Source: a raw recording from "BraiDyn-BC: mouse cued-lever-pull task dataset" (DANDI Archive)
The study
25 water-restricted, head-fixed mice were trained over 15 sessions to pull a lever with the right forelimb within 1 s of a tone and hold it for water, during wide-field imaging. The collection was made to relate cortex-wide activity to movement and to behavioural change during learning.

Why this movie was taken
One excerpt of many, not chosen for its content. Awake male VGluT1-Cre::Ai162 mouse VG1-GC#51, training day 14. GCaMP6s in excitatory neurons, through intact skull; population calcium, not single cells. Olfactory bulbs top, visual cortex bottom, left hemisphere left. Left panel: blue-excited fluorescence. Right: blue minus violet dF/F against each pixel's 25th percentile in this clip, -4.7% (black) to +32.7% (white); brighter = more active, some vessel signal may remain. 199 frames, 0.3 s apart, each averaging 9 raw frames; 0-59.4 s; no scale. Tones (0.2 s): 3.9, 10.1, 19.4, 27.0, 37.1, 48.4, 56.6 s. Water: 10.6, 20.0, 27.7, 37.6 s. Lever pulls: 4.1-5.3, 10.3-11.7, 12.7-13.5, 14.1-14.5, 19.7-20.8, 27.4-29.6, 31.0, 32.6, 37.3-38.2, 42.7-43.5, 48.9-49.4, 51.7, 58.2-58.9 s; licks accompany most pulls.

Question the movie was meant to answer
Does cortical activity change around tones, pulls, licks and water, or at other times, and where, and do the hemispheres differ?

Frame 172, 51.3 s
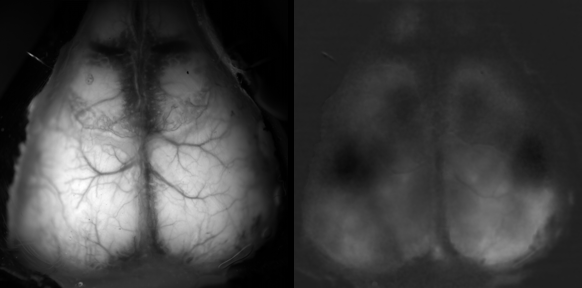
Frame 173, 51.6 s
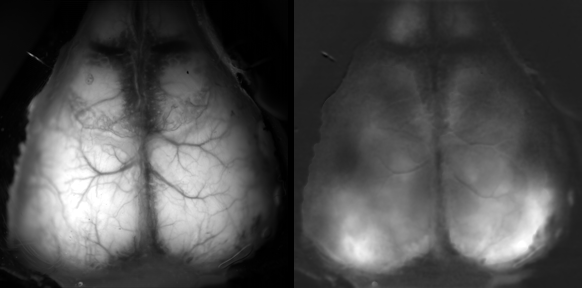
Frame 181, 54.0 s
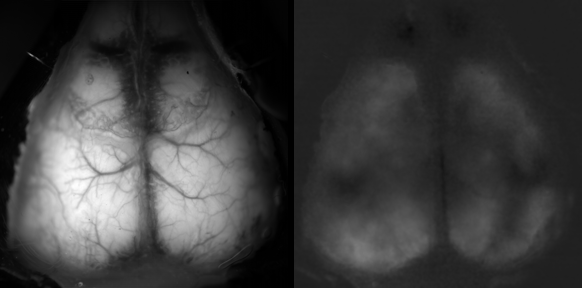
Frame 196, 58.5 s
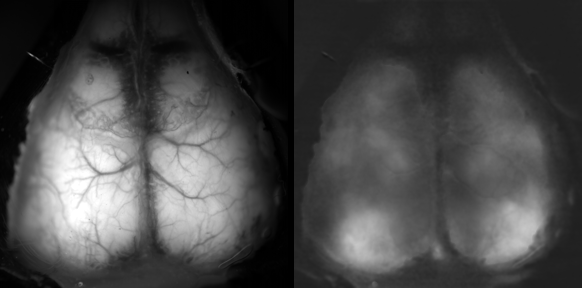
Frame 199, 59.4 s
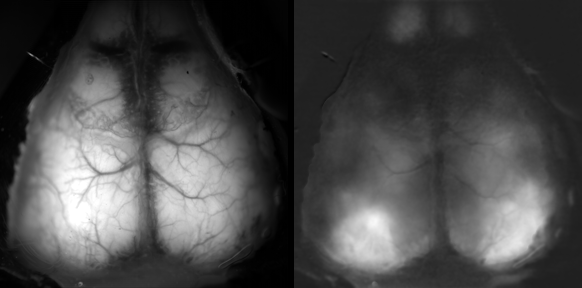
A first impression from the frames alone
Late, visual-dominated surges around unrewarded pulls while frontal motor cortex is weak or below rest. At 51.6-52.5 s and 58.5-59.4 s visual cortex reaches the strongest signal of the movie, with the left focus clipping the display at 52.5 s, while frontal cortex is weak, fading or below rest. Earlier pulls, including unrewarded or uncued ones at 4.1, 12.7 and 42.7 s, gave broad sensorimotor bursts with weaker visual signal, so neither a lever pull nor missing water explains it alone. The first surge starts before the logged pull and has no logged licks, and posterolateral visual patches are already up at 57.6 s before the second. Both follow the cued pull at 48.9 s that earned no water. A change in task engagement, eye position, pupil or incoming light is possible (inference). The uncorrected blue fluorescence reportedly rises almost as much in the first surge, which argues against a violet-subtraction artefact.

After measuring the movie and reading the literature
Two unusually large visual-cortex surges near lever pulls
Late in this one-minute clip, two of a mouse's 13 lever pulls came with visual-cortex activity about two to three times larger than at any typical earlier pull, while touch-movement areas responded as usual, and nothing recorded here shows why.

What could not be tested comes first. This session has no eye video, light at the eyes was not available, and I could not compare all its pulls. The cause therefore stays open.

What is seen: at 2 of 13 pulls in this clip, and at 0 of 48 in the five other movies, visual cortex exceeded 15% and outran limb somatosensory cortex. In the first, visual signal climbs from -1% at 51.0 s to 22% at 51.6 s and 28% at 52.5 s, and is gone by 54.3 s. In the second it rises from 3.5% at 57.9 s to 22% in the last frame, so its decay is unseen. The other 11 pulls peak at 5.5-12.4%. Raw blue fluorescence shows most of the rise, implied violet does not step up, and the images shift by under a tenth of a pixel. The surges remain the largest with four different baselines. Averaging and display cannot have made them, though they blur onset and clip the peak. Excerpting matters more: one minute of thirty cannot tell whether such surges are rare in this session.

The first reader's picture of a silent front is only half right. Somatosensory cortex rises 13-14% both times. Frontal cortex is weak in the first, but reaches 7.7% in the second, within the 7.0-12.7% of other pulls. The lead over the first logged pull is at most 0.4 s, shared with somatosensory cortex, and the 57.6 s patches lie within earlier fluctuations.

Several results count against a special reading. The same mouse on day 7 shows the same posterior map at about half the size, and one brief event nearly as far outside prediction (6.8 versus 8.9 residual SD). Mouse 48 has several visual-dominated moments away from pulls. Visual signal followed movement closely earlier in this clip (r=0.82) but only loosely in day 7 and three other mice (0.17-0.67), so I drop my claim that a movement-proportional signal broke down. Earlier unrewarded pulls lack the surge, and two events cannot test outcome or disengagement.

The source paper already reports visual activity matching pupil dilation around pulls, and others report visual with paw activation and little net frontal change at running onset. I favour eye- or arousal-linked visual recruitment at about 50%, as inference. Real light at the eye is a serious rival at 25%: the box was dark, and excitatory visual cells respond little to running in darkness. What remains new is only the size, in one mouse, twice.

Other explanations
1. Light reaching the eyes (leak past the shield or a box event): about 25%. For: visual-only excess, both hemispheres, fast onset, twice late and in no other clip. Against: coincidence with two pulls and normal S1. No step in implied violet or dark corners excludes a lamp or detector change, NOT light the mouse saw. Untestable here.
2. Spontaneous visual events that happened to fall on pulls: about 13%. For: visual-dominated events away from pulls in 2 of 5 movies, the brief 12.6 s event in this mouse being nearly as far outside prediction. Against: those are mostly 0.3-0.6 s; surge 1 stays above half maximum about 2.1 s.
3. Reward omission, outcome or disengagement: about 10%. For: both surges follow the unrewarded 48.4 s trial, rewards having stopped after 37.6 s. Against: in this clip the other unrewarded or extra pulls (4.1, 12.7, 14.1, 31.0, 32.6, 42.7, 48.9 s) peak at 5.5-12.0%. n=2, and the session-wide comparison was not possible.
4. Artefact: about 2%. Blood, motion, subtraction, duplicate frames, display scaling and baseline choice were each checked and do not produce it. Averaging 9 raw frames (0.3 s) blurs onset order but cannot create it.

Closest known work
Nearest: PMC12307678 (opened), same dataset; same: VISp rises after pulls with pupil; different: no two- to threefold surge described. PMC10592480 (opened in passages): transient visual-cortex activation with paw activation and minimal net anterior lateral frontal change at locomotion onset; similar layout, but running and averages, not single exceptional pulls. PMC5883328 (opened in passages): arousal depolarizes then hyperpolarizes V1 but only hyperpolarizes LM and barrel; here lateral visual areas rise. PMC5030095 (opened in passages): excitatory V1 largely non-responsive to locomotion in darkness. PMC10506534 (opened in passages): saccade-responsive cells across visual areas, single cells. PMC12334691 (opened in passages): pupil constriction drives retinal output relayed to V1, not in complete darkness. PMC9671502 (opened in passages): wide-field self-initiated lever pulls, visual cortex least predictive; no such surge in passages read. PMC11787536 (abstract only): omission signals in visual cortex, for images. Left as new: only the size at 2 pulls of one mouse, unexplained.

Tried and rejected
WITHDRAWN: my earlier argument that visual signal is normally proportional to movement. r(visual, load sensor) was 0.82 before 50 s here and 0.88 in the resting clip, but 0.42 in the same mouse on day 7 and 0.17, 0.45 and 0.67 in the other mice; S1 is the area that tracks movement (0.82-0.93). Breaking the movement relation is therefore common, and the 20.3 and 12.8 point excesses are weak evidence. Rejected as causes: lamp step, hemodynamics, motion, duplicates, clipping, baseline choice. A -1.3 s onset from my detector was a window error. ROIs in mice 117, 48 and 109 were placed by eye. Not testable: eye, pupil, light at the eye, session-wide outcome.

